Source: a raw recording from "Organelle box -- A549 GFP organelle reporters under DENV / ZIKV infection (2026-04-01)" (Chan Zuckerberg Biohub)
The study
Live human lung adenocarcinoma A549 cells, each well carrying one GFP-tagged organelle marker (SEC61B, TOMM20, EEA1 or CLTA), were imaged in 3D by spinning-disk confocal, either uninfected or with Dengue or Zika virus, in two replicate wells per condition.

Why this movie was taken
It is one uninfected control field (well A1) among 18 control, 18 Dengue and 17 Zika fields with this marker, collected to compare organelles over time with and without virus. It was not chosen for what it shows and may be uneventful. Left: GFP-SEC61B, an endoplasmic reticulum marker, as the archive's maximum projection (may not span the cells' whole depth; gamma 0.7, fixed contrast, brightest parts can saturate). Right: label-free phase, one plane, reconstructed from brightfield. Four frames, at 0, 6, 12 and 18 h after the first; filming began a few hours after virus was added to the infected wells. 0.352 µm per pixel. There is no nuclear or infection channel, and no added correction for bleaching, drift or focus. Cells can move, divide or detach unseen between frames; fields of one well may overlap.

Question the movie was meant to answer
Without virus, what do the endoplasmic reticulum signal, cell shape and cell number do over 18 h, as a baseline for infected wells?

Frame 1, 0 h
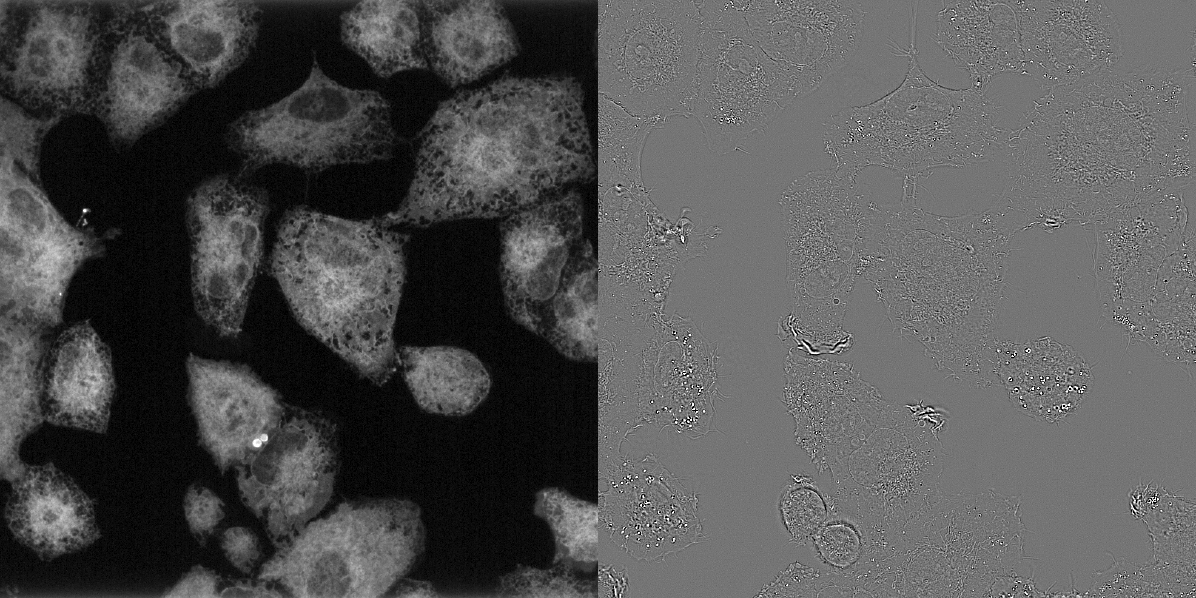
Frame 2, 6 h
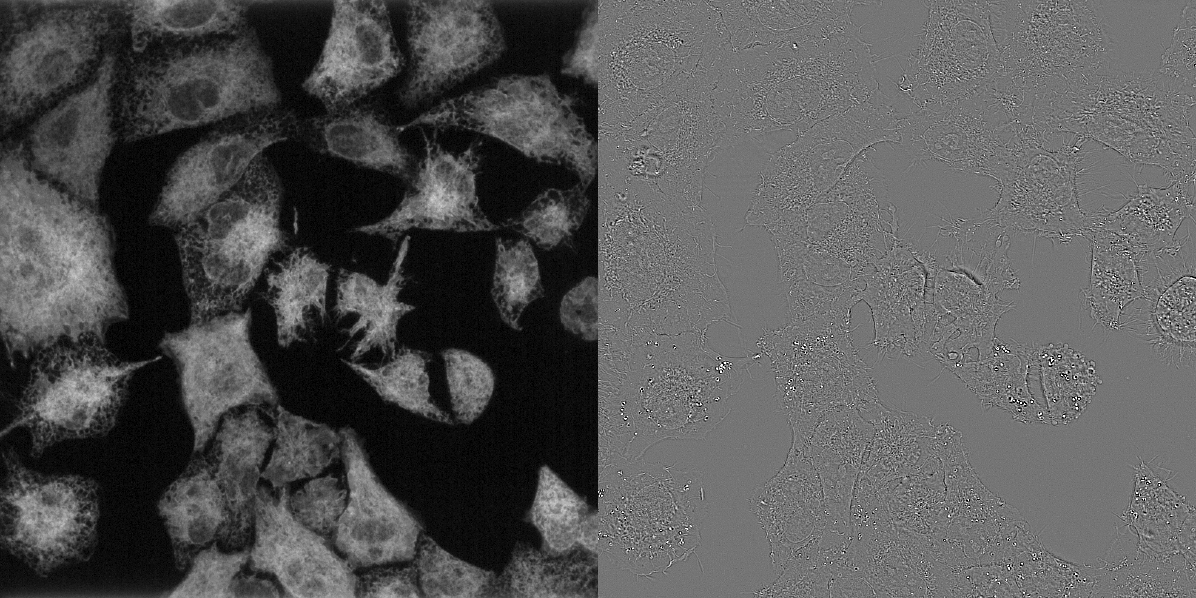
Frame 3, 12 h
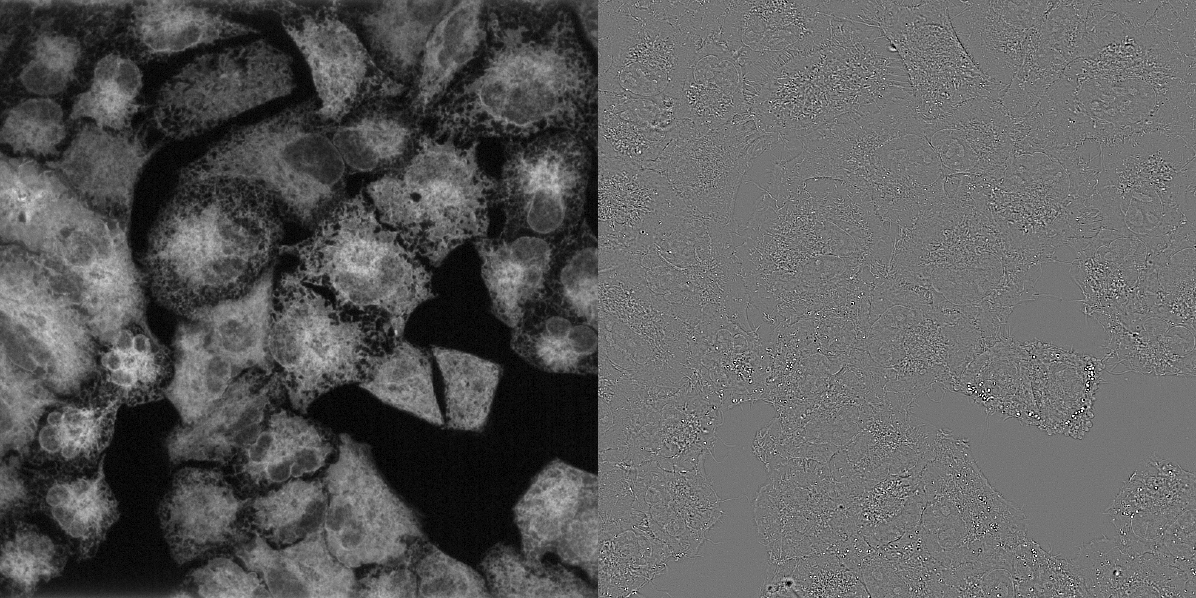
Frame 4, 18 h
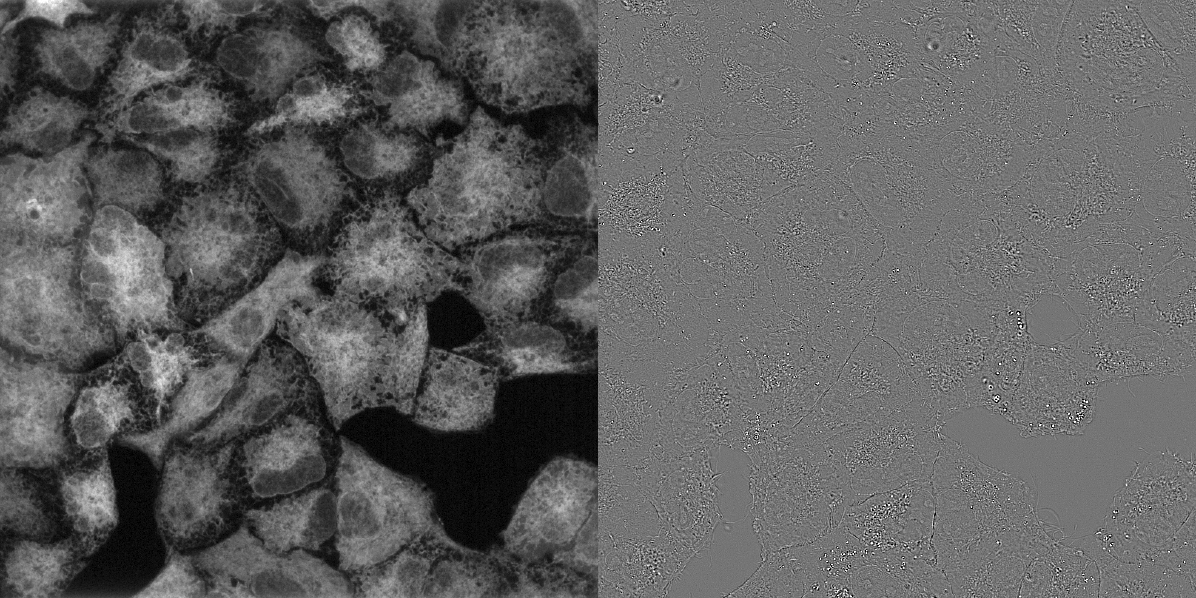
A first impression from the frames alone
Rosettes of ER-rimmed compartments around dense ER, mostly replaced by fewer, larger compartments six hours later. Seen: at 12 h several small cells hold clusters of dark compartments, each rimmed by SEC61B. In one lower-left cell they ring a bright ER centre. At 18 h the cells in matching positions have fewer, larger compartments, and the lower cluster has one long nucleus where a row of compartments lay. Known: SEC61B also marks the outer nuclear envelope, and nuclei can reform lobed or ring-shaped after mitosis. Inference: these are probably nuclei of young daughters, deformed around a centrosome or microtubule focus, or separate chromosome-containing compartments that later coalesce. Several such cells appear in the frame after a clear rise in cell number. That suggests a reversible post-mitotic state rather than terminal fragmentation. Cell identity across six hours is tentative, and vacuoles remain possible.

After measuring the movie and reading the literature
Flower-shaped nuclei in some probable daughter cells
In four fields of uninfected human lung cancer cells, 16 of 117 scored cells had a nucleus that looks like three or more small lobes, usually beside dense endoplasmic reticulum; 8 of the 16 stood where cells had probably just divided, and two of four looked clearly simpler six hours later.

What cannot be tested comes first: there is no DNA or centrosome marker, only one projection every 6 h, and no tracking between frames. The cause is therefore inferred.

What is seen is real. At 12 h four cells of this uninfected field carry three to five dark compartments, each rimmed by SEC61B, around or beside dense ER. Their brightness and phase texture mostly match ordinary nuclei in the same movie, and SEC61B is known to label the outer nuclear envelope, so they are most likely nuclear lobes or small nuclei. The projection may make folds look like separate bodies and may hide lobes under ER; 14 of 38 cells in that frame could not be scored.

Six hours later, in matching places, two of the four are clearly simpler, one partly, one not. The first reader's 'mostly replaced' is too strong, and rotation or overlying ER could explain part of it.

Recent division explains some of these cells. In four control frames 16 of 117 scored cells have three or more lobes; 8 of the 16 stand where one or two cells were followed by more, smaller ones. The cleanest case is one division in another field of the same well: an oval nucleus for three frames, then two half-sized lobed neighbours with a similar total ER signal (1656 before, 1791 after). In the main movie two large cells are followed by four small ones (ER 3659, then 4191), three of them lobed. Lobed cells are also smaller (677 against 948 um2, p=0.023).

Much speaks against a simple rule. Eight of the 16 have no traced division. One large cell stays lobed for at least 12 h without dividing. Two-lobed cells are not smaller than one-lobed ones. In another group only one of four presumed daughters had three lobes. The groups were picked partly because they held lobed cells, scoring was unblinded, and cells in a field are not independent.

For the baseline, lobed nuclei occur without virus in all four control fields opened, so they cannot alone mark infection. The one Dengue and one Zika field opened show, by eye, many look-alikes around brighter, more compact ER; this was not counted.

The nearest paper opened describes doughnut nuclei formed at mitotic exit when TPX2 is in excess (PMC7072206); lobed nuclei in cancer cells are also known. What may be new is a passing rosette in untreated A549, resting on few cells. The archive's z-stacks and predicted nucleus channel, or imaging every few minutes from anaphase, would settle it.

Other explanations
1. Stable or interphase-made lobed or multinucleate A549 nuclei (about 0.3 as the main cause; certain for some cells). For: the persistent lobed cell, 8 of 16 untraced, bilobed nuclei common in controls. Against: smaller size of cells with 3 or more lobes; the oval-mother-to-lobed-pair case.
2. Apparent replacement from different cells, rotation of a flat lobed nucleus, or ER hiding lobes (about 0.45 for the 'replacement' part). For: 6 h gaps, maximum projection, 2 of 4 not clearly simplified. Against: positions and order are kept.
3. Separate micronuclei or karyomeres after faulty mitosis (about 0.2, compatible with a post-mitotic origin). Cannot be told from joined lobes in a projection.
4. Vacuoles (about 0.05). For: a few compartments are darker than plain nuclei. Against: nuclear-like phase texture and rim; no other nucleus seen in those cells.
5. Virus in the control wells (about 0.03). For: Dengue and Zika fields show similar shapes around a brighter, more compact ER mass. Against: both uninfected wells show them without that ER knot.
6. Terminal fragmentation (about 0.03). Against: cells in matching places are spread and attached at 18 h.

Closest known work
Nearest: PMC7072206 (opened): TPX2 overexpression in RPE-1 gives doughnut nuclei formed at telophase around stable astral microtubules, present in re-plated post-mitotic cells, often with the centrosome inside. Same: nuclear shape set at mitotic exit around a microtubule focus (our focus is only inferred from dense ER). Left as possibly new: untreated A549, rosette shape, apparent smoothing in 2 of 4 cells.
PMC4350100 (opened): YB-1 knockdown in HeLa gives lobulated G1 nuclei, reduced by low nocodazole; says lobulated nuclei are otherwise rare except in aged, myeloid and cancer cells, so lobed cancer nuclei are themselves not new.
PMC13327547 (opened): progerin-expressing U2OS lobulate only after mitosis; uninduced cells under 3% misshapen. Differs: mutant lamin; no reversal in the passages read.
PMC8699624 (opened): Zika and Dengue compact ER into a toroid around the centrosome beside a bean-shaped nucleus (SNB19). Differs: infection, bean not rosette.
PMC13288479 (opened): Zika and West Nile replication vesicles cluster at the MTOC in A549; nuclear lobes not found in the passages read.
PMC12863304 (abstract only): paclitaxel causes nuclear aberrations in interphase through SUN2, a non-mitotic route.

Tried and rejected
Two automated rimmed-disk detectors: they scored ER mesh and missed obvious Dengue rosettes; their counts are not used for or against. Phase did not outline the lobes. The descendants of the rounded pair seen at 0 h in the main movie could not be identified at 6 h, so the most direct test within this movie failed to run. No virus-versus-control count was made because scoring was unblinded and only two virus fields were opened.

